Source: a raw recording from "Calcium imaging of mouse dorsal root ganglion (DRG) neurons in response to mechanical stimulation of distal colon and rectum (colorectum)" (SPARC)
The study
The authors image whole DRGs ex vivo, still connected to the colorectum, to characterise the mechanical and chemical sensitivity of colorectal sensory neurons and where they lie in thoracolumbar and lumbosacral ganglia.

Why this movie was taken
It is one of many routine recordings, not chosen for what it shows. L6 DRG, female mouse, 19.5 weeks, zymosan group; VGLUT2 sensory neurons express GCaMP6f (brighter when calcium rises). Stimulus, read from the file name: fluid flow along the colorectal lining (mucosal shear); onset times not recorded. Only a small share of a ganglion's neurons serve the colon. Widefield. Top: fluorescence as deposited, reduced in size. Bottom: same field, aligned, each spot's rise over baseline relative to its surroundings (black none, white 7%), lightly smoothed in space and time; it hides field-wide changes, and focus shifts, movement or drifting debris can light it up. Rings or crescents during shifts are probably dust. 175 frames, one in 12 of 2100 kept, so brief events can be missed; 0 to about 35 s, timed from this mouse's other recordings. Scale not recorded.

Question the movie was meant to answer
Do any neurons in this ganglion change calcium during the recording, and if so which, when and for how long?

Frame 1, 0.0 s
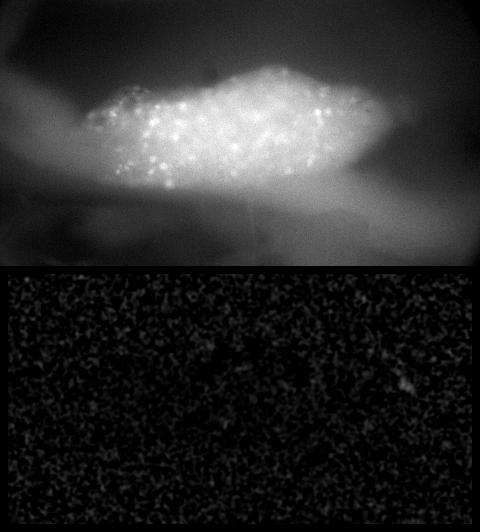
This is a whole L6 dorsal root ganglion, a spindle of sensory cell bodies continuous with the paler nerve or root trunks leaving its two ends. Each neuron sends one axon branch to the periphery and one to the spinal cord. The few that serve the colorectum have endings in the gut wall; flow along the lining should deform these endings and open mechanically gated channels, either directly or through signals from the epithelium. If spikes reach the soma, voltage-gated calcium channels open and GCaMP6f in the VGLUT2 neurons brightens, typically rising fast and decaying over a second or so. In other work, zymosan placed in the colon makes mice hypersensitive to colorectal distension (PMC3477568); whether it changed these afferents cannot be told from one recording.

At the start the ganglion looks quiet. Many somata stand out, especially toward one end, but steady brightness reflects reporter level, resting calcium and depth as much as activity, and the dense glow probably comes from out-of-focus neurons. The rise-over-baseline view shows no compact, soma-sized signal within the ganglion. Its one faint patch lies just beyond the tapered tip opposite the brightest somata, over dim tissue, so slight movement or drifting material is likelier than a firing neuron. Whether shear has begun is unknown.

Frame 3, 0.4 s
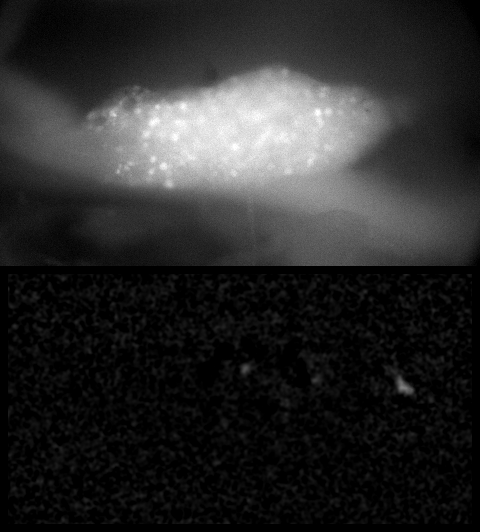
The ganglion may be showing its first soma-level calcium change, but the evidence is weak. A compact, roughly soma-sized rise appears in the upper middle of the ganglion by 0.2 s and is still there at 0.4 s. A fainter one lies close to a pair of steadily bright somata nearer the tapered tip. A neuron firing a few spikes could produce the first: calcium entering through voltage-gated channels would lift GCaMP6f within tenths of a second. However, neither spot coincides with an obvious brightening in the raw fluorescence, and neighbouring areas read darker than their surroundings, as a small tissue or focus shift would also produce. A steady decay in place would favour a neuron.

The strongest rise is still the patch just beyond the tip, now brighter and elongated. Its irregular shape and position over dim tissue still favour movement or drifting material over a cell body. Most somata, including the bright cluster at the opposite end, show no local rise, so there is no widespread response yet.

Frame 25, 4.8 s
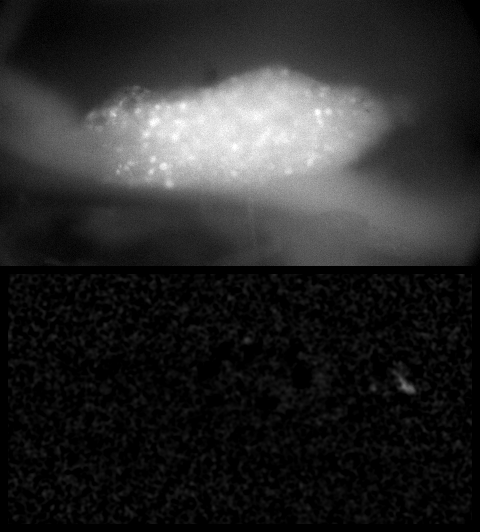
One neuron in the group of bright somata at the end opposite the tapered tip probably fired briefly. A compact, roundish rise of a few percent appears there by about 2 s, is strongest at 2.8–3.6 s, is faint by 4.2 s and gone by 4.8 s, without the paired dark areas a shift tends to leave. A short burst of spikes reaching the soma would do this: calcium enters quickly, then pumps and exchangers clear it over a second or two. Its immediate neighbours stay flat, so firing in that group was confined to one cell; whether shear or spontaneous firing drove it cannot be told.

The upper-middle spot seen at 0.4 s sinks into the background by about 1.2–1.4 s, returns weakly in the same place at about 1.8 s and then goes. Returning to one place favours a weakly firing neuron, though the signal is near the noise. A soma toward the tapered tip also rises faintly at 2.6–3.4 s, perhaps a few spikes. The patch beyond the tip peaks around 1.2–1.8 s, sinks and returns, changing shape, which still suggests movement. A small spot beside it from about 3 s is uncertain for the same reason.

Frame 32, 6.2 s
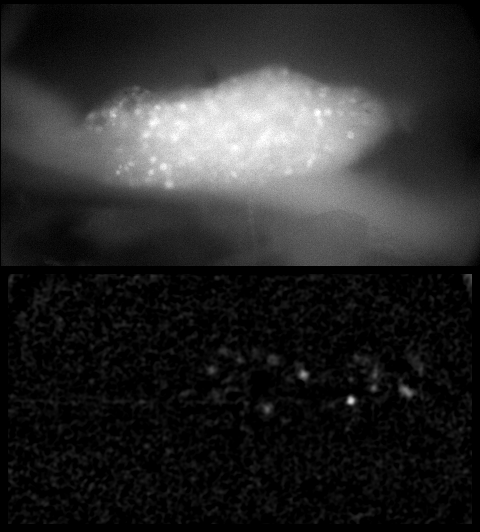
Several neurons are probably starting to fire together, the first sign of a multi-cell response. The clearest is a soma toward the tapered tip: it begins to rise at 6.0 s and by 6.2 s is a sharp, compact spot, with a matching cell body newly bright in the raw fluorescence. Its speed and size fit a burst of spikes opening voltage-gated calcium channels at the soma.

A second spot in mid-ganglion, where the tissue had been darker than its surroundings, and a broader one below it also brighten; they may be deeper, blurred neurons. Fainter patches nearby are less certain because the whole field shifts slightly at 6.2 s. Such a shift alone would not readily make one soma brighten before it.

Flow starting in the colon could both tug the preparation and excite the afferents, but that is a guess. The patch beyond the tip flares at 5.6 s, then splits and moves, supporting movement. The bright cluster at the opposite end stays quiet.

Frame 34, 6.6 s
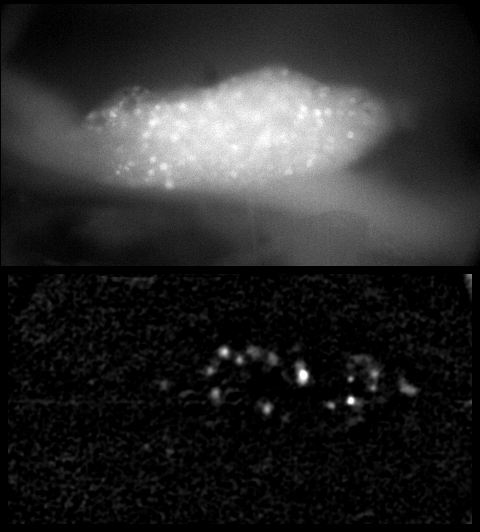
The multi-cell response is growing: about a dozen spots, mostly across the middle of the ganglion and the half toward the tapered tip, are now rising together. The strongest is beside the pair of steadily bright somata. It climbs steeply by 6.4 s and stays high at 6.6 s, so calcium is probably still entering with continued spiking. The raw fluorescence now resolves two touching somata there that did not stand out before: this cell and an inner neighbour on its side away from the upper margin. The signal also extends toward the upper margin, which suggests a third, weaker cell. I had called this spot perhaps deep and blurred, but it now looks superficial. The first responder, nearer the tip, stays bright rather than decaying.

A small soma beside the first responder begins to rise from about 6.4 s. Fainter spots along the upper margin and near the tip rise more gradually and hold their places, which favours neurons, though a focus change could add to them. DRG somata rarely synapse on each other, so this near-synchrony suggests a shared drive, possibly shear or a tug on the nerve. A tug could also recruit non-colonic afferents. The bright cluster at the opposite end remains largely quiet.

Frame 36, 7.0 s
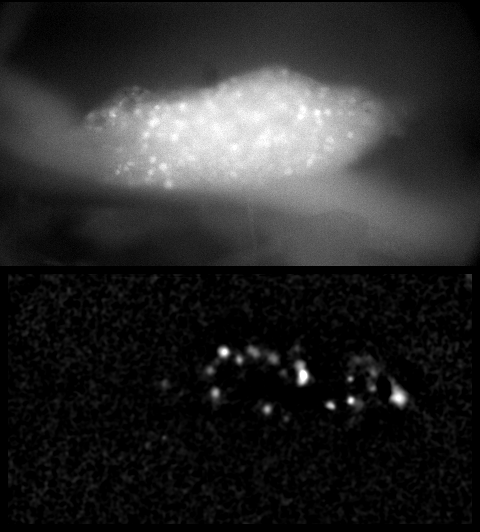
The responding neurons have moved from joint onset to separate time courses, as expected if each soma's calcium follows its own spiking. The strongest cell, beside the steadily bright pair, stays near its peak, and the signal touching it strengthens, supporting a second neuron there. A soma at the upper margin and a small one next to the first responder are still climbing, so calcium entry probably still exceeds clearance in them. The first responder is dimming by 7.0 s, and its cell body is less distinct in the raw fluorescence, which suggests its firing has slowed or stopped while pumps remove calcium.

These spots hold their places while the tissue moves, which strengthens the case for neurons. The patch beyond the tip instead spreads, then flares into a wedge beside a dark gap as the pale tissue there shifts: movement, not firing. The diffuse arc near the tip fades and may share that cause. The bright cluster at the opposite end remains quiet.

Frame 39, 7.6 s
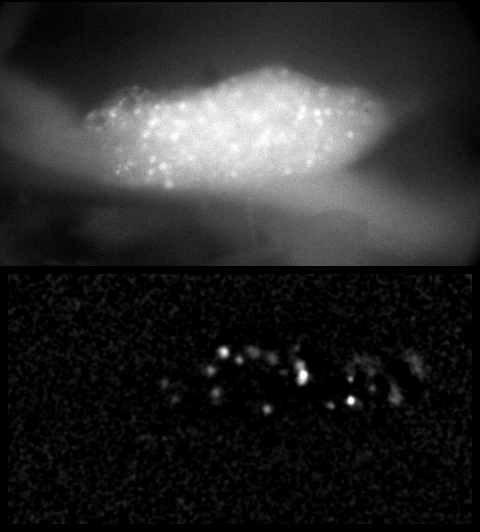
The responding neurons keep diverging, so the shared onset has given way to separate firing histories. The first responder dips at about 7.0 s and then climbs again to become one of the strongest signals by 7.6 s, with its cell body standing out in the raw fluorescence. A fall and renewed rise in one soma suggests that a short burst was followed by further spiking, so calcium entry again outpaces clearance. Its small neighbour does the opposite: it peaks at about 7.0 s and by 7.6 s is at less than half its peak, as expected from a brief burst followed by pumps and exchangers removing calcium.

The cell beside the steadily bright pair and its inner neighbour stay near their peaks, which suggests continued spiking, though GCaMP6f's own decay adds some lag. The upper-margin soma has stopped climbing, and several weaker spots in mid-ganglion dim slightly. Two faint spots toward the quiet end are too weak to call.

The wedge beyond the tip collapses by 7.4 s and splits into two diffuse patches, again movement. The neurons' signals outlast it, so movement alone is unlikely to explain them.

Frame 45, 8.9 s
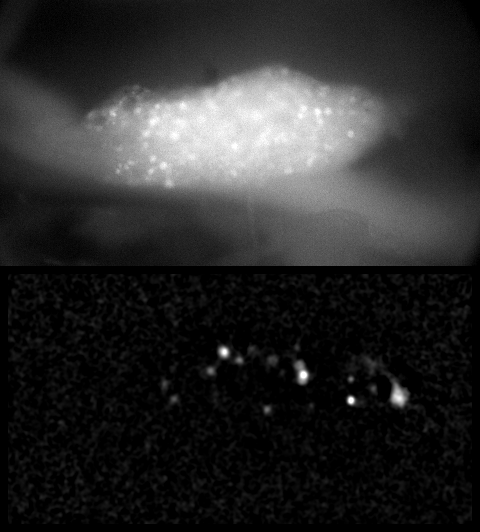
The leading neurons now hold a raised calcium level rather than recovering. The cell beside the steadily bright pair, its inner neighbour, the upper-margin soma and the first responder toward the tip all stay strong through 8.9 s, more than two seconds after the joint onset. One brief burst would probably have decayed visibly by now, so continuing spikes may be balancing calcium removal, as in a slowly adapting afferent; slow clearance from these somata could also contribute. A lasting focus change could mimic such a plateau, but other spots do not share it: one in mid-ganglion fades, and the small neighbour of the first responder is nearly gone by 8.4 s, having risen and fallen in about two seconds. Those cells have probably stopped firing. The neighbour on the margin side of the cell beside the pair begins to weaken near 8.9 s.

Of the two faint spots toward the quiet end, one strengthens and the other persists in place, making weak neuronal responses more plausible. Beyond the tip, a patch flares at 7.8–8.2 s, weakens, then strengthens again as a pale tissue edge comes and goes: repeated movement, not firing.

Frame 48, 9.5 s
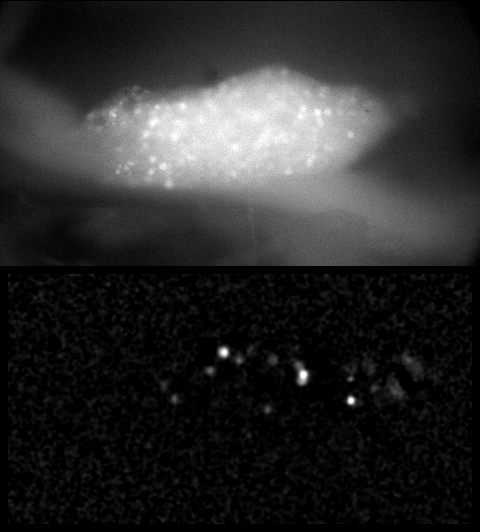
Four neurons keep their calcium raised while weaker responders slowly recover, so the response is narrowing to a few cells. The soma beside the steadily bright pair, its inner neighbour, the upper-margin soma and the first responder toward the tip change little through 9.5 s, about three seconds after the joint onset. Continued spiking, with calcium entry roughly matching removal, remains the likelier cause, though slow clearance could contribute.

The margin-side neighbour of the first of these dims while that soma stays bright, which supports separate cells and suggests the neighbour's firing has slowed. The lower mid-ganglion spot and one of the two faint spots toward the quiet end also weaken; the other faint spot persists. The small neighbour of the first responder is back near baseline.

Beyond the tip, the bright patch collapses by 9.3 s and reappears as two diffuse pieces around a dark gap as the tissue shifts. The four somata hardly change during this, so that movement does not drive their signals. No new neuron joins.

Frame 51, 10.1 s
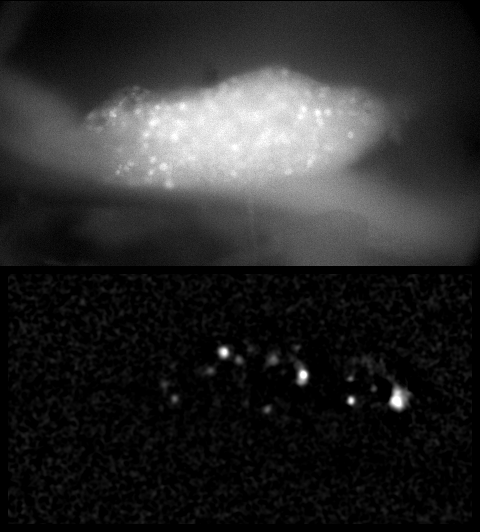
The leading neurons still hold raised calcium, about 3.5 s after the joint onset, but one of them may be starting to recover. The first responder toward the tip dims and shrinks slightly by 9.9–10.1 s, while the upper-margin soma, the cell beside the steadily bright pair and its inner neighbour stay level. Slower firing in the first responder, with pumps and exchangers now outpacing calcium entry, would do this. However, its soma also turns from a filled disc into a ring in the raw fluorescence. GCaMP6f is usually kept out of the nucleus, so a small focus change could reveal this ring and alter its signal without any change in calcium.

The weaker spots mostly persist. One in upper mid-ganglion brightens and broadens slightly, too little to call renewed firing. Beyond the tip, the diffuse pieces give way to an intense, irregular flare as a ragged, pale tissue edge appears there: movement again, not a neuron joining.

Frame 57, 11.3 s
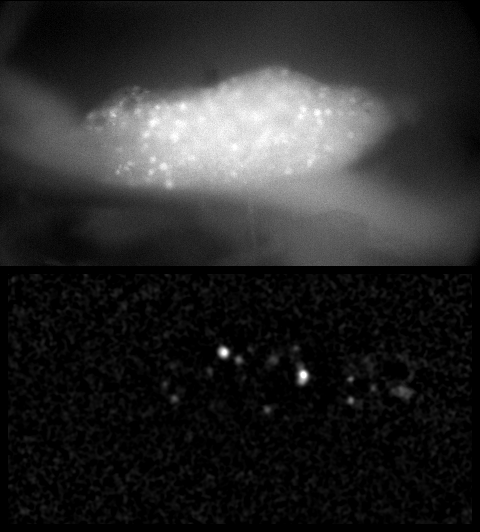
The first responder is now recovering, leaving three neurons to carry the strongest sustained response. Its signal falls steadily from 10.1 s to a faint spot at 11.3 s, and its ring of cytoplasm dims in the raw fluorescence. Firing has probably slowed or stopped, so pumps and exchangers lower its calcium over a second or so. The movement beyond the tip flares and collapses twice in this time without disturbing the decline, so the focus change I considered at 10.1 s is now a less likely cause.

The cell beside the steadily bright pair, its inner neighbour and the upper-margin soma stay high, nearly five seconds after the joint onset. If one stimulus drives all four, they probably adapt at different rates, though differing calcium clearance could contribute. Several weak mid-ganglion spots also fade, and no new neuron joins.

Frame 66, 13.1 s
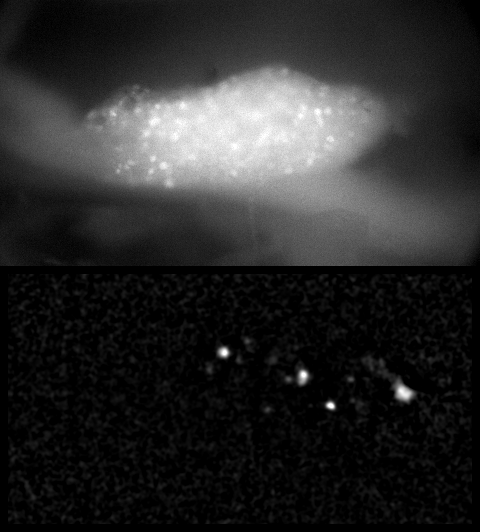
A neuron that fired briefly at the joint onset has become active again, so the stimulus or background drive is still exciting cells several seconds later. This is the small neighbour of the first responder, lying on its side toward the bright pair. It peaked at about 7.0 s and was back at baseline by about 8.5 s; now it is faint by 11.7–11.9 s and climbs to a peak at about 13.0 s stronger than its first, with its cell body again distinct in the raw fluorescence. A rise lasting over a second suggests calcium building up during repeated spikes. It climbs straight through a collapse and return of the movement beyond the tip, so movement is an unlikely cause. Renewed or uneven flow at its ending, or intrinsic bursting, could explain a second burst.

A second soma, on the quiet-end side of the cell beside the pair, appears from about 12 s and is probably a truly late recruit, since it showed no clear earlier response. The first responder has meanwhile returned near baseline, and the faint spots toward the quiet end have faded. The cell beside the pair, its inner neighbour and the upper-margin soma stay high.

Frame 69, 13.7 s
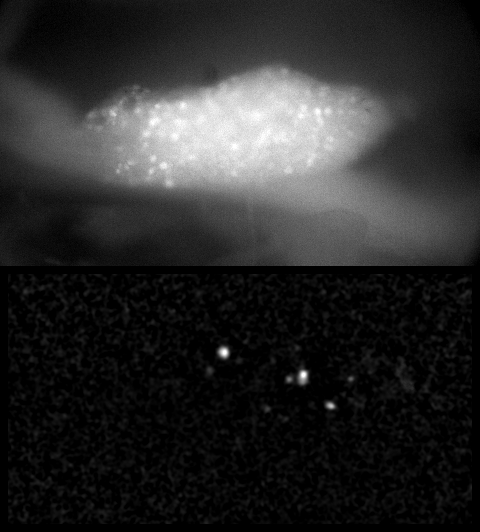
The small neighbour of the first responder is already recovering from its second burst, so it fires briefly and repeatedly while the leading cells stay raised. Its signal is strong at 13.1 s but falls steadily to about half by 13.7 s, and its cell body becomes less distinct in the raw fluorescence. Its firing has probably slowed or stopped, so calcium removal now exceeds entry. The movement beyond the tip collapses over the same 0.6 s, so a small focus change could add to the fall, though it would have to spare the other bright somata.

The cell beside the bright pair, its inner neighbour and the upper-margin soma remain high, about seven seconds after the joint onset; the first of these has been declining very gradually since about 12.5 s. Continued spiking or slow calcium clearance could hold them up. The late recruit on the quiet-end side of the cell beside the pair keeps strengthening. Two faint patches near the upper margin fade.

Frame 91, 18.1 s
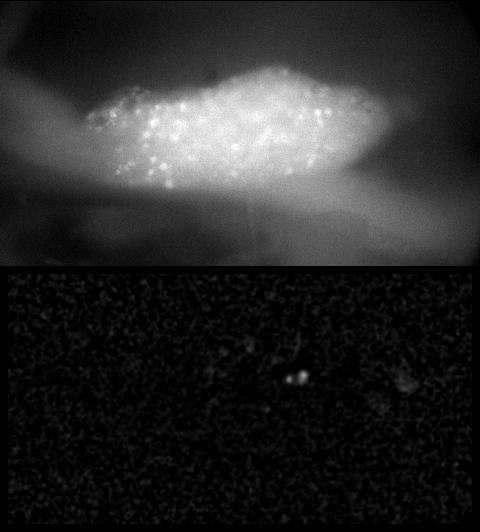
The multi-cell response is winding down, though not in every cell: from about 14 s several active neurons lower their calcium at different rates, perhaps because the shear stopped or the afferents adapted. The small neighbour of the first responder is faint at 14.5 s and nearly gone by 15.1 s. The upper-margin soma begins to fall near 13.7 s, loses about half its rise by 15 s, is a faint spot by 16.7 s and is lost in the background by 18.1 s. Calcium that clears so quickly once it starts to fall makes slow clearance alone an unlikely explanation for the seven-second plateau before it; continued spiking probably held it up.

The cell beside the bright pair declines more slowly, reaching about half its rise by 18 s. Its inner neighbour declines least and is now the clearer cell body of the two in the raw fluorescence, so calcium there probably still enters or clears very slowly. The soma on the quiet-end side of this group, seen from about 12 s, strengthens to a peak near 15.5 s and holds, probably a neuron with weak ongoing activity. The movement beyond the tip keeps coming and going without interrupting these changes, so refocusing is an unlikely cause.

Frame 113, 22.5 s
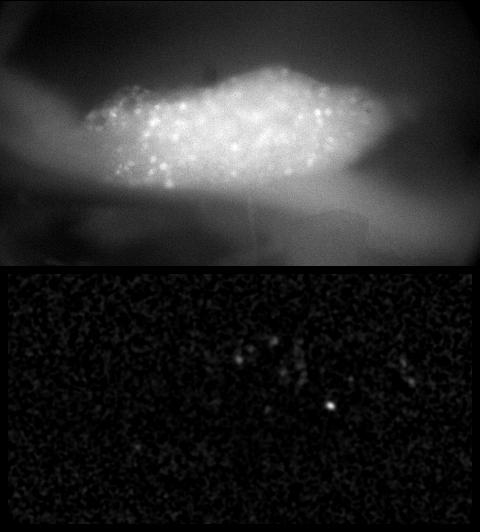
The small neighbour of the first responder fires a third time, stronger and longer than at the onset, while the cell beside the pair recovers. Its signal is flat at 18.1 s, faint by 18.9 s, climbs to a peak around 21–22 s and is slightly weaker at 22.5 s. A rise over two to three seconds suggests calcium building up during repeated spikes, and it climbs steadily while the movement beyond the tip collapses and returns, so movement is an unlikely cause. With peaks near 7, 13 and 21 s, this neuron bursts repeatedly rather than adapting once; intermittent flow or intrinsic bursting could drive it.

The cell beside the pair falls to a diffuse trace by 20.3 s, as expected if spiking slowed and calcium was cleared, and the small spot on its quiet-end side fades with it. The inner neighbour, however, still stands out in the raw fluorescence with most of its rise intact; the rise-over-baseline view under-reports so long a change. From about 20 s a weak signal returns at the upper mid-ganglion place of an onset responder, and another spot appears near the upper margin at about 21 s. Both hold their places, which favours weakly firing neurons over a focus change.

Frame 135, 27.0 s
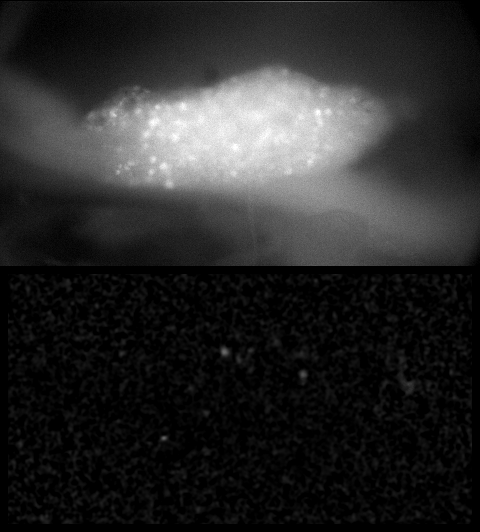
The small neighbour of the first responder ends its third burst, and two of the leading cells begin to stir again. Its signal is still strong at 23.3 s, drops sharply by 23.9 s, is faint at 24.7 s and lost by 25.5 s. Firing has probably stopped, leaving pumps and exchangers to clear the calcium within about two seconds. This is similar to the upper-margin soma's recovery, so slow clearance alone again seems unlikely to explain the longer plateaus there.

The weak upper mid-ganglion signal fades by about 24 s while a spot just beside it persists, so two neighbouring neurons may be alternating. From about 26 s the upper-margin soma and the cell beside the bright pair each rise again in their earlier places, and by 27.0 s both are compact, clear spots well below their first plateau; renewed firing is likely. The inner neighbour beside the pair is still raised and fading only slowly. A tiny signal also grows from about 25.5 s against the edge of a steadily bright soma at the quiet end; no matching dark edge appears, so a small neuron or process beside it is likelier than a slight shift. The tissue beyond the tip keeps moving.

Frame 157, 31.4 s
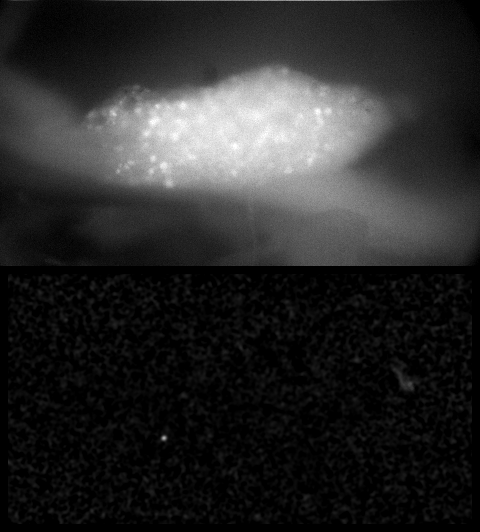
The upper-margin soma and the cell beside the pair, two leaders of the first response, go through a second, weaker round of activity and then fall quiet. The cell beside the pair peaks at 27.8 s and the upper-margin soma at 28.4 s; both weaken by 29.2 s, brighten together at 30.0 s and are lost by 31.4 s. Short bursts separated by calcium removal would fit, and the differing first peaks favour separate firing in each. The joint rise at 30.0 s coincides with a flare beyond the tip, so movement may contribute, but the field's small shift outlasts the signals and does not explain their fall. Two faint spots toward the tip at 28.4–29.2 s lie at earlier responders too, so a renewed shared drive, weaker than the first, is plausible. Whether it was another bout of flow cannot be told.

The inner neighbour beside the pair never returned to baseline and still stands out in the raw fluorescence. The tiny signal beside the bright quiet-end soma grows gradually and persists through 31.4 s, making a slow calcium rise there more plausible than displacement.

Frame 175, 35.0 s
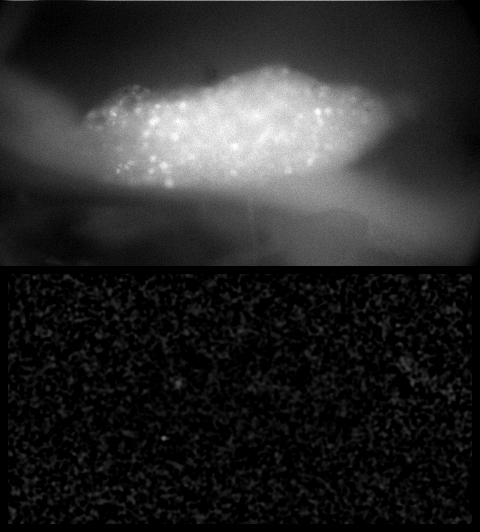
The ganglion ends the recording close to quiet, but two neurons have not fully recovered. The inner neighbour beside the bright pair, raised since the joint onset, still stands out in the raw fluorescence with roughly half of its plateau left, about 29 s later. Sustained low-rate firing or very slow calcium clearance could hold it there; the steadily bright somata next to it show no such lasting rise, so a focus change is unlikely. The tiny signal beside the steadily bright quiet-end soma stays strong through about 33.2 s, then weakens to a faint point by 35.0 s. Such a slow rise and fall in one place favours weak, prolonged firing followed by calcium removal.

At the upper margin, a compact spot rises from 31.8 to 32.6 s and is nearly lost by 33.4 s. It lies some soma widths from the upper-margin soma, so it is probably a different neuron firing one short burst. A diffuse patch toward the quiet end at 35.0 s is too weak to call.

The upper-margin soma and the cell beside the pair stay near baseline after their second round. The ganglion's main response remains the joint onset near 6 s, with brief, repeated and sustained responders. Without stimulus times, these cannot be assigned to shear or spontaneous activity.

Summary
Each DRG neuron carries signals from its peripheral ending toward the spinal cord. When spikes invade the soma, calcium enters and GCaMP6f brightens; pumps and exchangers then clear it. This ganglion was nearly quiet at first, apart from one probable brief burst at about 2–4 s and traces elsewhere. At 6.0–6.6 s about a dozen soma-sized signals rose almost together, mostly in the middle and toward the tapered tip, suggesting a shared drive. Their time courses then diverged. The first responder, near the tip, dipped at 7.0 s, climbed again and recovered from about 10 s. Its small neighbour fired three separate bursts, peaking near 7, 13 and 21 s. The upper-margin soma held a plateau until about 13.7 s and was lost by 18.1 s; the cell beside the bright pair fell more slowly, to a trace by 20.3 s. Both rose again, more weakly, at about 26–31 s. An inner neighbour touching the cell beside the pair rose at the onset and never returned to baseline. Otherwise the ganglion ended close to quiet at 35.0 s.

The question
Largely answered for whether, which and when. Yes, several neurons changed calcium. The most secure are the cell beside the bright pair (about 6–20 s and 26–31 s), its inner neighbour (from about 6.2 s to the end), the upper-margin soma (about 6.4–18 s and 26–31 s), the first responder (6.0 to about 12.5 s) and its small neighbour (about 6.4–8.5, 11.5–15 and 18.5–25 s). A soma on the quiet-end side of the cell beside the pair was raised at about 12–21 s. The 6.6 and 10.1 s frames show the shared onset and plateau, and 18.1 s the recovery. The weaker spots remain less certain because the field shifted slightly at onset. The patch beyond the tip is movement. Why they fired is not answered by this movie. In another shear recording of this ganglion, the upper-margin soma, the first responder, its small neighbour and the inner neighbour rose again, mostly near 8–9 s, so the responders are reproducible. In a probable distension recording several of them responded, but the first responder did not. This makes colonic input more plausible and a simple tug less so, but without stimulus times or tracing it is not proof.

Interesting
1. Neurons that started together stayed active for very different times, from about two seconds to the rest of the recording. They may adapt at different rates, or clear calcium differently; the quick recovery of the upper-margin soma favours continued spiking for its plateau. Confidence: high that durations differ, low on cause. Test: repeat timed shear, and compare with calcium decay after a fixed train of nerve-evoked spikes.

2. One small neuron burst three times, and two leading cells returned together at 26–31 s. Intermittent flow, gut contraction or intrinsic bursting could do this. Confidence: high that activity recurred, low on cause. Test: record flow and gut movement on the same clock, with a no-flow control.

3. The first responder answered in both shear recordings but not in the probable distension one, as a mucosal afferent would, while the upper-margin soma answered in all three, like a muscular-mucosal afferent. Both classes are described in mouse L6 ganglia (PMC6513768). Confidence: low to moderate, from one ganglion. Test: repeat both stimuli with recorded onsets.

4. The onset was nearly synchronous and included touching somata. A common stimulus or nerve tug is simplest, but coupling through satellite glia, reported to increase in mouse ganglia after chemically induced colitis (PMC4602093), could contribute. The later divergence of these neighbours argues against tight coupling. Confidence: low. Test: gap-junction block, a sham tug without flow, and saline-treated controls.

5. Most of the steadily bright somata at the quiet end did not join. They may serve other targets, or have high resting calcium that leaves the reporter little room to brighten. Confidence: moderate that they stayed quiet, low on why. Test: high potassium at the end of recording, and retrograde tracing from the colon.

